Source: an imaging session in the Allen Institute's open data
# Taking turns: each kind of scene, even a blank one, has its own busy cells in upper visual cortex

Covering a screen with moving stripes ought to be a good way to excite the visual cortex. In the tissue described here it added nothing to the total. About a thousand excitatory neurons produced 0.46 calcium transients per cell per minute while the stripes drifted, and 0.48 while the screen was plain grey. What changed was which cells were active. Those that had been busiest in front of the blank screen fell quiet within half a second, and others responded in their place.

The same exchange ran through the whole hour. A small patch of stripes, flashing squares, photographs and a film each called up their own minority of cells, and those cells returned when their stimulus did. The mouse added an experiment of its own by breaking into 25 short sprints, which strengthened the responses to stripes and left a lull behind them.

## The circuit and the experiment

Layer 2/3 of primary visual cortex receives visual input largely through layer 4 and passes its output to deeper layers and higher visual areas. Its excitatory cells connect to each other and are held in check by local inhibitory neurons.

This session, from the Allen Institute's V1 Deep Dive project, imaged six planes 146 to 226 micrometres deep, in a field about 400 micrometres wide, six times a second. The six-month-old female mouse made the calcium indicator GCaMP6s in excitatory neurons. Many cells appeared in more than one plane; counted once each, the 1,488 outlines amount to about 983 cells. Cells that never lit up are probably missing, as are many in the shadow of a large blood vessel. The glow of the surrounding axons and dendrites, called neuropil, was subtracted from each cell and is treated separately below.

The mouse was head-fixed, free to run, and had no task. It saw drifting stripes (gratings) that either filled the screen or were confined to a 30-degree patch, scattered black and white squares, photographs flashed about three times a second, a 30-second film shown 30 times, and five minutes of grey.

The standard properties were present. Responses began about a tenth of a second after a grating appeared. Of all cells, 37% were tuned to the direction or spacing of the patch gratings and 28% to those of the full-screen gratings. The squares revealed a receptive field in 13 to 20%, depending on the criterion, while 22% distinguished among photographs and 53% followed the film. In all, 83% passed at least one of these five tests, but hardly any passed them all.

A transient here means a clear jump in a cell's fluorescence, probably a burst of spikes. Calcium imaging misses many single spikes and makes cells look more selective than electrodes do (Siegle and colleagues, 2021), so a quiet cell need not be silent. All measurements below come from this one session, and the mechanisms are interpretations.

## Rare events, shared out by stimulus

**Strong activity is scarce.** The median cell produced 0.73 transients a minute, about one every 80 seconds, and nine cells in ten lay between 0.26 and 1.6. A typical transient raised fluorescence by 35%, and one in twenty raised it by more than 110%. Large ones took a little over a second to fade by half. In a typical second, 1.1% of cells began a transient, and the busiest second of the hour involved 8%. Even its preferred patch grating drew a transient from a typical tuned cell on only half of the trials.

Cells did act together, in small groups. There were 451 moments of unusual coincidence, where independent cells would have produced about ten, yet the median one involved just 22 cells within half a second. Some were cued by the stimulus, but they were as frequent on grey. Such sparseness is what one expects if inhibition keeps most cells well below the threshold for bursting, and only a close match to a cell's inputs lifts it over.

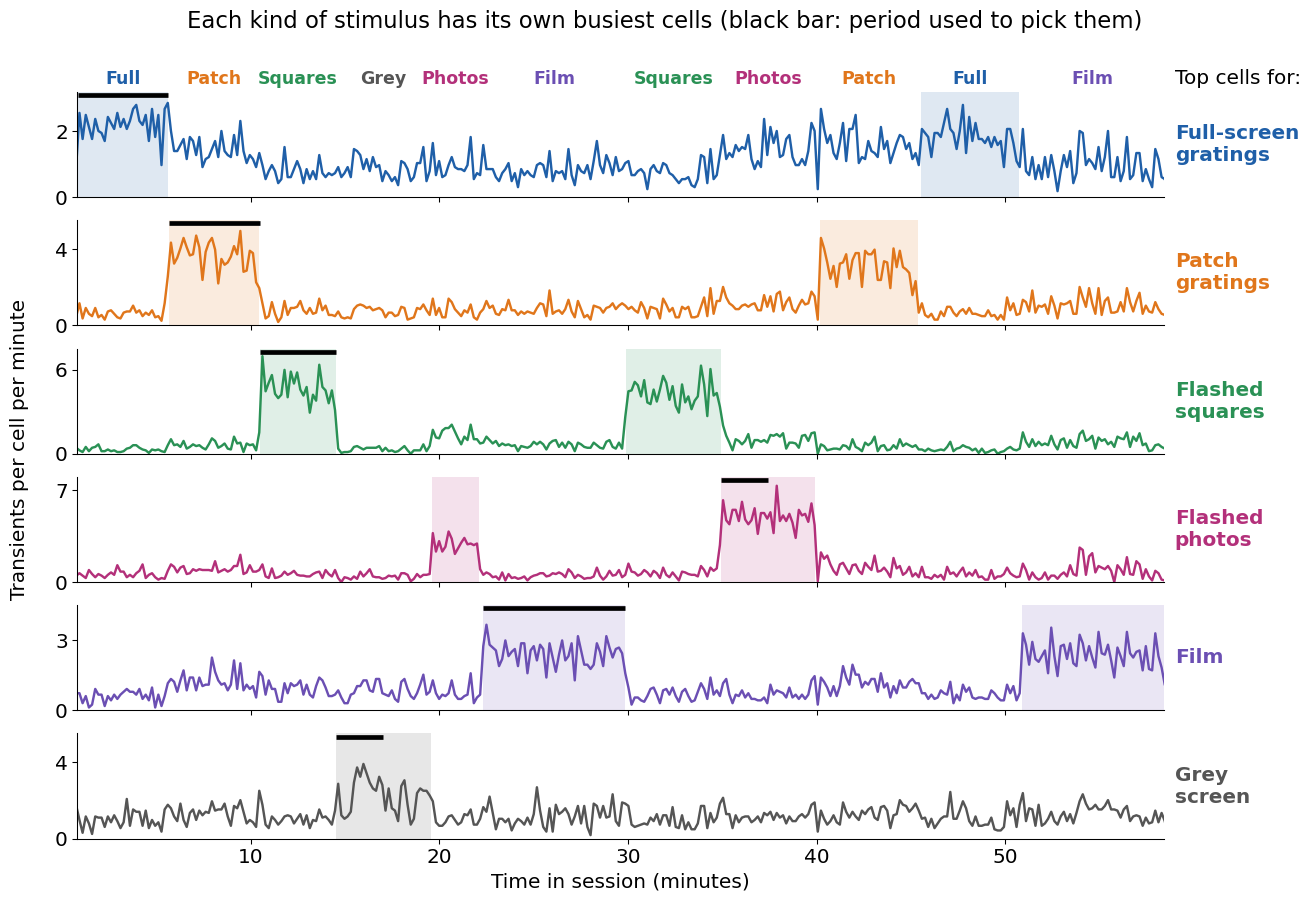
**Each kind of stimulus has its own busy cells.** Each row of the figure follows the 98 cells, a tenth of the population, that were most active during one sample of one stimulus. Shading marks every showing of that kind of stimulus. The cells picked from the first block of squares, for example, gave 4.4 transients a minute when squares returned, but fewer than one during full-screen gratings or grey.

Of the 98 busiest cells for any condition, 51 to 76 were again among the busiest in a second sample of it. Two different conditions shared about 15 on average, where chance gives 10. The closest pairs, the two kinds of grating and the film and grey, shared about 26. Across all cells, activity levels correlated at 0.69 to 0.84 between blocks of the same stimulus that began 19 to 45 minutes apart, but at only about 0.15 between blocks of different stimuli (0.05 to 0.25, depending on how activity is counted). Nearly half the population, 447 cells, reached the top tenth for something. None did so for everything.

Slow drift cannot explain this, because consecutive blocks were as unrelated as distant ones. The pattern also held when the mouse stood still with a mid-sized pupil, and when its gaze was near the usual position. The groups are not mutually exclusive: being busy for one stimulus simply says little about the next. The full-screen group was the least distinct, and responded nearly as much to the patch.

Are these cells specialists for a type of stimulus, or for particular things in it? Both seem to occur. The first and second halves of the film recruited largely different cells (correlation about 0.2, against 0.7 for the same half seen again), so content matters greatly. Yet two different sets of photographs recruited much the same cells (about 0.48, against 0.53–0.64 for the same set), and activity during photographs said little about activity during the film. Flashing alone is not the reason, since the squares came at the same pace and recruited other cells. My guess is that any few dozen photographs share enough features to find the same cells, whereas 15 seconds of film offer less variety.

Weak agreement between stimulus types is known from the Allen Institute's earlier survey (de Vries and colleagues, 2020). Here it extended to two classic probes of visual cortex. Cells whose receptive fields could be mapped with squares were no more likely than the rest to be tuned to patch gratings, at roughly a quarter against a third.

## What a large grating turns off

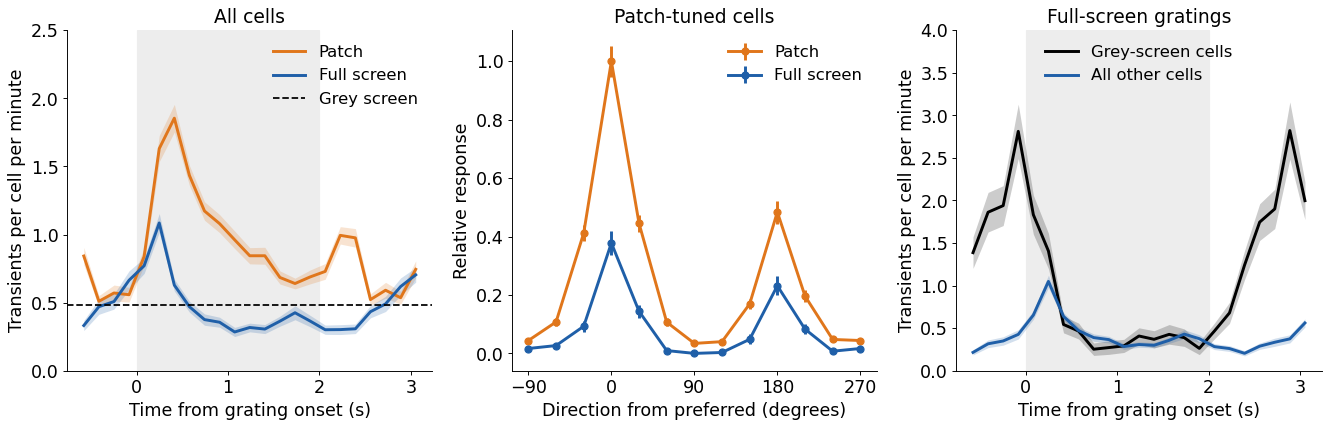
**A small patch drives twice the activity of the whole screen.** The patch evoked 1.05 transients per cell per minute, against 0.46 for full-screen gratings. The full screen produced a brief onset response, after which the population sank to 0.35, below its rate on grey (left panel; shading marks the grating). The patch's advantage was as large in the early blocks as in the late ones, and survived restriction to still periods with similar pupil size. The uncorrected neuropil showed it too. A more permissive measure of events reduced it to 1.5-fold, but again put the full screen level with grey.

The 364 cells tuned to the patch kept only 38% of their response when their preferred grating filled the screen (middle panel). Their preferences changed little: among the 154 cells tuned to both, preferred orientation differed by a median of 10 degrees. Not all cells favoured the patch. Of the 482 tuned to either stimulus, 51% responded at least twice as strongly to the patch and 26% at least twice as strongly to the full screen.

This is surround suppression, strong enough here to cancel the population's net response. In other experiments, inhibitory neurons containing somatostatin pool excitation across layer 2/3, respond well to large stimuli and suppress the excitatory cells (Adesnik and colleagues, 2012). Suppression is also stronger in stationary mice (Ayaz and colleagues, 2013), and this mouse mostly stood still. Inhibitory cells were not recorded, however. The patch may also have been somewhat off the centre of these receptive fields, so that its edge contributed to the drive.

**The cells of the blank screen stop for gratings and restart in the pauses.** Spontaneous activity was unevenly spread. The tenth of cells that were busiest in the first half of the grey period ran at about four times the population average in the second half.

The one-second grey pauses between gratings give an independent view of such cells (right panel). The 98 cells most active over the long grey period dropped to 0.35 transients a minute once a full-screen grating had been on for about half a second. That was about the rate of all other cells. When the grating vanished they climbed steadily, reaching 2.3 a minute late in the pause, close to their 2.5 on prolonged grey. The other cells stayed near 0.37. The effect appeared in both grating blocks and on trials without running, and 68 of the 98 cells changed in this direction. The patch had a milder effect, lowering the group from 1.85 to 0.83.

The climb could be mistaken for anticipation of the next grating. But on the eight trials in which no grating came, the cells simply carried on at about 2.4 a minute, which fits release from suppression. Nor are they blind cells that only idle: 67% of them followed the film. A plausible account is that they sit unusually close to threshold, so that background input makes them burst until a stimulus recruits inhibition. Reduced input from cells that prefer uniform fields would look the same. Either way, the flat population total conceals a roughly sixfold swing in one tenth of the cells.

## A sparse sequence that survives a narrowed eye

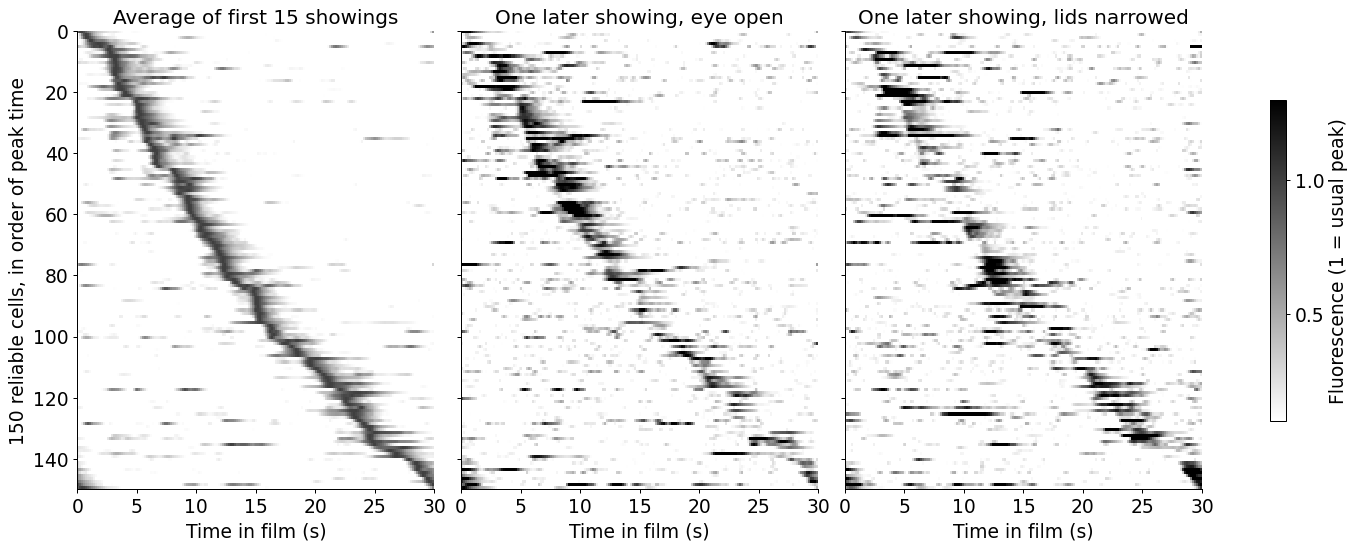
**The population marks each moment of the film.** The 187 most reliable cells were each strongly active for a median of only 1.2 seconds of the 30, and together they formed a sequence spanning the film (the figure shows 150 reliable cells). Half a second of activity on a single showing identified the moment in the film to within one second 85% of the time, where chance is 8%. The information was thinly spread: 300 randomly chosen cells achieved 64%, and 100 achieved 38%. It was also stable, since the sequence from the first block of showings still gave 81% in the second block, about half an hour later.

Late in the session the eyelids narrowed. For about 80 seconds the tracked opening of the eye was roughly 40% of its usual area, and the camera often lost the pupil. The sequence continued (right panel), identifying the moment 80% of the time, against 85% with the eye open. The film-locked part of the response weakened by about a sixth, while total activity was about a quarter higher than in the rest of that block.

Enough of the pupil probably stayed uncovered to form an image, and cells that respond mainly to contrast would tolerate the dimming. The extra activity might come from the moving lid or from a change in the animal's state. This was one episode with imperfect eye tracking, but it suggests that an eye that looks half shut can still be driving an orderly cortical response.

## Sprints and their aftermath

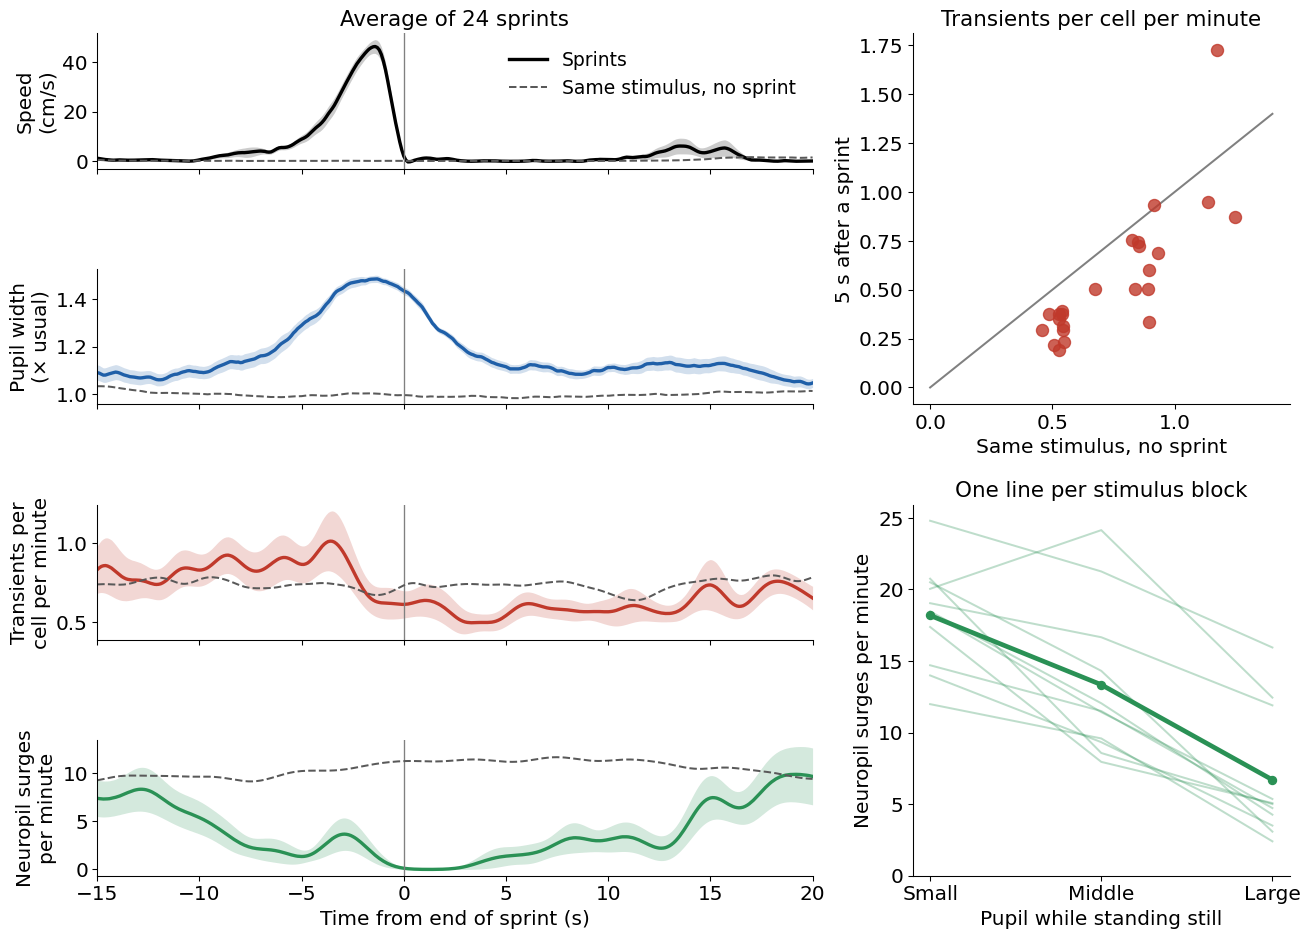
**Tuned cells respond more during a sprint, and the population quietens afterwards.** The 25 sprints had a common shape: a few slow steps, acceleration to a median peak of 58 centimetres a second, and an abrupt halt, all in about seven seconds. The pupil widened by nearly half. Twenty-four sprints fell within stimulus blocks and can be compared with the same stimulus at other times.

The population gave little warning. In the three seconds before the first step it produced 0.77 transients per cell per minute, against 0.75 expected, although the pupil was already 7% wider than usual.

Running is well known to strengthen visual responses, and it did so here. On the 25 grating trials during which the mouse ran, tuned cells responded about 45% more strongly to their preferred grating. The gain appeared in 10 of the 11 sprints concerned and persisted at high speed, when the grey-screen cells were losing about a third of their activity. The population total shows little of this. It rose by 34% on average in the first two seconds, but in only 14 of the 24 sprints, and at top speed it was no higher than expected.

The total changed more consistently afterwards. In the five seconds after stopping, activity was 26% below expectation, and it was lower after 22 of the 24 sprints (upper right panel). It was still 19% down in the next five seconds, and then recovered gradually. The grey-screen cells lost 37%. The film remained about as readable as usual, although only 40 seconds of it fell in these periods.

Most of the lull remained in comparison with moments of similar gaze (20%) or of relatively large pupil (16%). One rival is harder to dismiss. The image was 1 to 2% dimmer after sprints, and against equally dim moments most or all of the lull disappeared. Dimming could come from widened blood vessels or a small shift in focus, but it is also what less neural activity would produce, and it was no greater in the large vessel's shadow.

Other work found that arousal without movement lowers spontaneous firing in visual cortex (Vinck and colleagues, 2015), so arousal that outlasts the sprint is one candidate. Yet a wide pupil alone did not quieten these cells: in the standing mouse they gave 0.86 transients a minute with a large pupil and 0.81 with a small one. Adaptation to the extra drive of running is another possibility.

**Calm brings surges in the neuropil that few cell bodies join strongly.** About ten times a minute, the neuropil across the field brightened by roughly 8% for half a second. In the standing mouse these surges came 18 times a minute when the pupil was small and 7 times a minute when it was large, and the difference had the same sign in all 11 blocks (lower right panel). From the start of each sprint to five seconds after its end there were 7 in total, where 50 were expected. Running therefore cannot be producing them by shaking the brain.

A surge was accompanied by transients in only about 14 cells, against 9 in an ordinary interval of the same length. The small coincidences among cell bodies described earlier did not follow the same rule either: they came 6.8 times a minute with a small pupil and 8.6 with a large one. The surges probably reflect the synchronous input typical of quiet wakefulness, which arousal is known to suppress. They may well evoke single spikes in many cells, which would be lost here along with the neuropil signal. They rarely evoke large bursts.

## Neighbours are barely more alike than strangers

**The groups are intermingled.** Two cells favoured the same one of the six conditions 17% of the time, which is chance, whether they were 20 or 300 micrometres apart. The mix did not change clearly with depth. Preferred orientations differed by about 45 degrees, also chance, at nearly every separation.

Spontaneous correlations were weak and almost flat. For cells at least two planes apart they averaged 0.016 at sideways distances of 25 to 100 micrometres and 0.014 beyond 300, and were lower still if more neuropil was removed. Immediate neighbours within one plane reached 0.04, but that excess vanished between planes and may be spilled light.

The clear spatial order was the map of visual space. Receptive fields shifted by a quarter to a half of a stimulus square per 100 micrometres of cortex. The similarity of film responses declined accordingly, from about 0.023 within 100 micrometres to 0.015 beyond 300.

Position in this block of cortex thus says roughly where a cell looks, and almost nothing about what will make it burst. That presumably depends on which of the many passing axons it has connected to. Average activity varied less than threefold across very different scenes, while most of the busiest cells were replaced. An area reading this layer would probably learn far more from which cells are active than from how many.

